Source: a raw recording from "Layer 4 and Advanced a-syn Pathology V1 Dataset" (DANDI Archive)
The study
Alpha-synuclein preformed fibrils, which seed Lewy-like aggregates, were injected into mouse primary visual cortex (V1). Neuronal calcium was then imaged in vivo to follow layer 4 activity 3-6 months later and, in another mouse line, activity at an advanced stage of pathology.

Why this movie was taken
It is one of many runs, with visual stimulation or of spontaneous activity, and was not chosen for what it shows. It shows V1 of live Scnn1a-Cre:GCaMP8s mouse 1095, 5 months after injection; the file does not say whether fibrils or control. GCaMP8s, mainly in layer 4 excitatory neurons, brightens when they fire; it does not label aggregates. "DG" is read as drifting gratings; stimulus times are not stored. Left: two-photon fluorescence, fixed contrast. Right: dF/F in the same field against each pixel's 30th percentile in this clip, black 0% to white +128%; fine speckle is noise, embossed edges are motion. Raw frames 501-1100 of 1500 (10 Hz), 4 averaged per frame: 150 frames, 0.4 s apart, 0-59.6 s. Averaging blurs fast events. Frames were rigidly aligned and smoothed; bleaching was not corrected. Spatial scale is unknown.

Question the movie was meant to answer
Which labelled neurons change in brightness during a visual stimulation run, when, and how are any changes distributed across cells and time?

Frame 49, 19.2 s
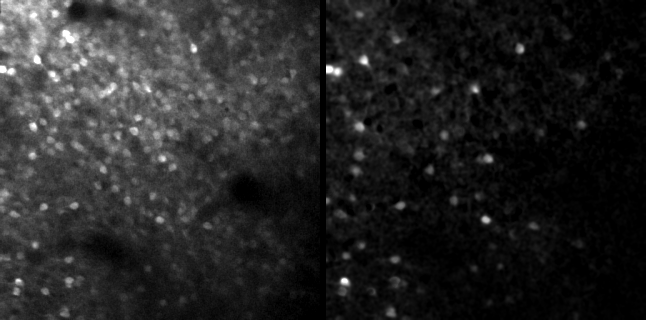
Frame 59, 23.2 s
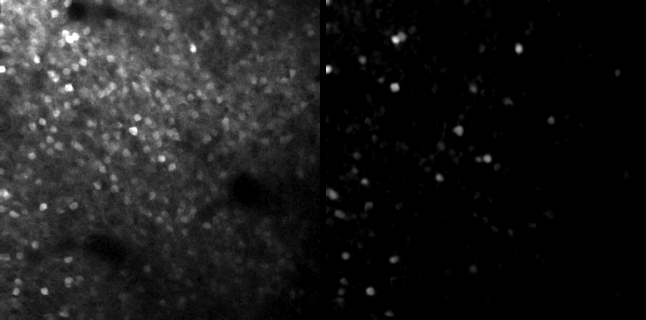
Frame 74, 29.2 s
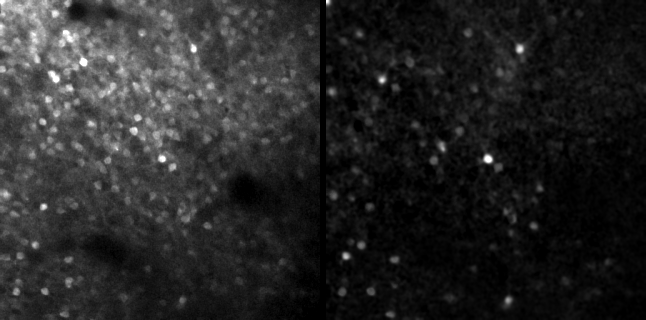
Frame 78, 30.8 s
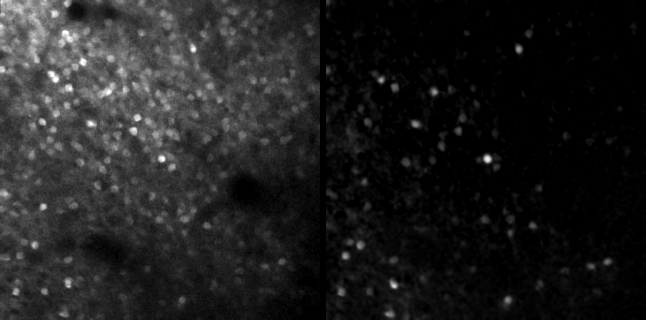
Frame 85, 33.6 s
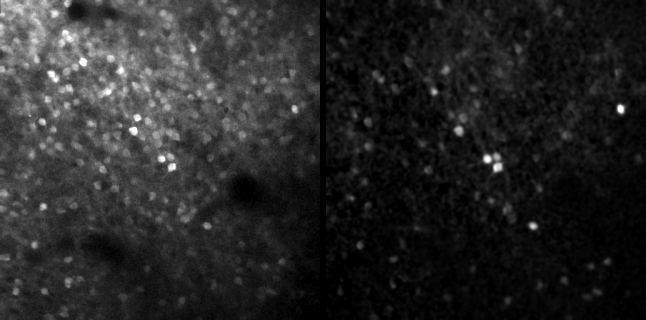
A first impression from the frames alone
Off-schedule activity or movement events come just before changes in which neurons stay active for many seconds. Seen: three shared rises break the 4 s rhythm (18.0-18.4, 39.2-39.6 and 47.6 s), with movement or blur at least at the first two. Soon after each, neurons with unusually long activity switch on: the far and central neurons and the edge cell's touching neighbour by 19.2 s, the vessel and field-edge neurons at 40.0-40.4 s, and a sustained densely labelled neuron at 48.4-49.2 s. Ordinary on-schedule waves mostly recruit shorter responses. Inference: a brief movement or arousal event may reset which small set of layer 4 cells holds persistent activity, while gratings drive briefer responses on top. Arousal is known to change V1 gain. The main alternative is a lasting small focus step that brings different somata into the plane, which dF/F against one baseline would show as long activity. Three events are few, and long-active cells are also reported in the spontaneous run.

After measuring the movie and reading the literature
Tissue jolts often precede seconds-long neuron activity
In one minute of recording from a mouse's visual cortex, 12 of 34 long-lasting brightenings of neurons began around two moments when the image was disturbed, but short brightenings also follow such moments and the tissue may shift then, so a reset of brain activity is not shown.

What the claim needs most cannot be tested: there is no record of running or pupil, no stimulus times and no structural focus reference. Two tests that could be run went against it. Without two clusters, the link between long events and preceding image disturbance disappears (p=0.27; collapsed to 15 clusters p=0.22). And the preference for long over short onsets does not repeat in the other five movies pooled (p=0.37).

What is seen is simpler. On a weak 4 s rhythm, a few neurons switch on within a frame or two and stay bright for 10-20 s: the far neuron from 19.2 to 31.2 s, the vessel neuron from 40.4 to 54.4 s, the edge cell from 40.0 to 53.6 s. Of 34 sustained onsets in this clip, 6 fall at 7.6-8.4 s and 6 at 18.4-19.2 s, around the two strongest disturbances. The first is on schedule and was overlooked. Of the reader's three triggers, 18.0-18.4 s is strong, 39.2 s weak, and 47.6 s fails. All 34 onsets together follow disturbance more than circular shifts predict (p=0.008), as they do in 1 of 5 other movies, the same mouse's next run.

Are these events real activity or tissue sliding into focus? Mostly activity: 29 of 34 brighten in the pattern of the soma already there; 24 of 28 measurable events fall back, 18 without a large change in dark structure at that moment; and 26 of 32 fall more slowly than they rise. At 19.2 s 19 cells step up and 3 down. But focus is not cleared. At 7.6 and 40.0 s ups and downs nearly balance (8/7, 9/7), 15 of 34 onsets sit in the top quarter of structural change, the surroundings of three named cells change at onset, and the vessel neuron may be two overlapping cells.

The reading I keep is that activity rises in general around some disturbances, while the tissue sometimes settles slightly elsewhere (about 0.55). That the animal moved is inference. Locomotion is known to raise V1 activity, layer 4 included (PMC5030095), and axial movement is a known confound in V1 imaging (PMC7318612). What is left as new is only the timing of long events, in one minute of one mouse with weak repetition.

Averaging four frames could smooth bursts into plateaus but not create 10 s events; the 60 s excerpt hides some endings. Treatment is unknown, so nothing follows about fibrils.

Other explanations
1. Lasting focal or tissue step. Main cause 0.2; contributor about 0.6. For: the three items under 'against' above; lower-envelope changes symmetric at 8 s (17 cells up/18 down), 19 s (13/13) and 40 s (8/8), against 2/2 at 16 s and 4/3 at 36 s. Dark structure correlates 0.88-0.90 within epochs and 0.77-0.79 across boundaries near 8, 20 and 40 s. Away from active cells that contrast shrinks to 0.89-0.90 against 0.84-0.87, so part was contamination, but onsets still coincide with larger steps in 2 of 6 movies (main p=0.034, other6 p=0.025); 3 of 6 before cleaning. Against: 24 of 28 events return, 18 without a large step.

2. Chance or stimulus cycle. 0.2. For: p=0.22-0.27 after collapsing or dropping clusters; 22 of 34 onsets lie outside the two clusters. Against: six-movie pooled p=0.0002, five others 0.019, uncorrected.

3. Movement resets a select persistent set. 0.05-0.1. For: sustained-minus-short p=0.024 in this clip. Against: p=0.17 over six movies, 0.37 over the other five; short onsets follow disturbance here too in two of three measures (p=0.025, 0.088, 0.008).

4. Fibril pathology. Not testable: treatment is not stated. Sustained onsets occur in 6 of 6 movies, 7 to 34 each.

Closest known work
NEAREST: PMC5030095 (Pakan 2016; passages opened). Same: two-photon imaging of V1 excitatory cells, including layer 4, in behaving mice; locomotion raises calcium activity during gratings (47% of layer 2/3 cells locomotion-responsive; layer 4 not significantly different). Differs: locomotion measured; mean amplitudes compared rather than onsets of long events; no fibrils. Left as new: only the timing of 6 s or longer events against image disturbance, in one clip and weakly in five others.

PMC7318612 (Ryan 2020; passages opened). Same: axial movement in awake V1 imaging creates apparent activity linked to running. Differs: synaptic boutons with a vessel reference; says larger structures change relatively little for shifts of a few microns.

PMC8643497 (passages opened). Same: awake two-photon imaging in a fibril model; more spontaneous activity and larger whisking responses. Differs: layer 2/3 somatosensory cortex, striatal seeding, nine months; no change of persistent set in the passages read.

PMC11630621 (search abstract only, not opened). Slice plateau potentials under cholinergic modulation; a mechanism lead only.

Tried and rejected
- First disturbance measures (frame difference, raw sharpness): p<0.01 in the main clip, but sharpness falls when neuropil brightens. Replaced by correlation to a local template with mean fluorescence regressed out. Replication depends on the measure: 0 of 5 by frame difference, 1 of 5 by the final one.
- Registration shift: range about ±0.5 px, too noisy to date events.
- Static low-variance pixels: before/after correlation insensitive (0.966-0.98). Dark structure separated epochs better but was partly contaminated by active cells; cleaned in a check.
- Saturation: about 0.1% of pixels, enough to clip the dense cell; no duplicated frames.
- Processing: four-frame averaging can merge bursts closer than about 0.4 s into a smooth plateau, so continuous firing is not shown, but it cannot by itself make a 10 s event. The 60 s excerpt cuts off long events: sustained onsets could be scored only to about 54 s, and 4 of 34 returns came too late to measure. The dF/F panel's percentile baseline was not used for traces; left-panel values were (my own 30th percentile, with local background subtracted). Single plane: focus cannot be separated fully.
- p values are not corrected for multiple tests.

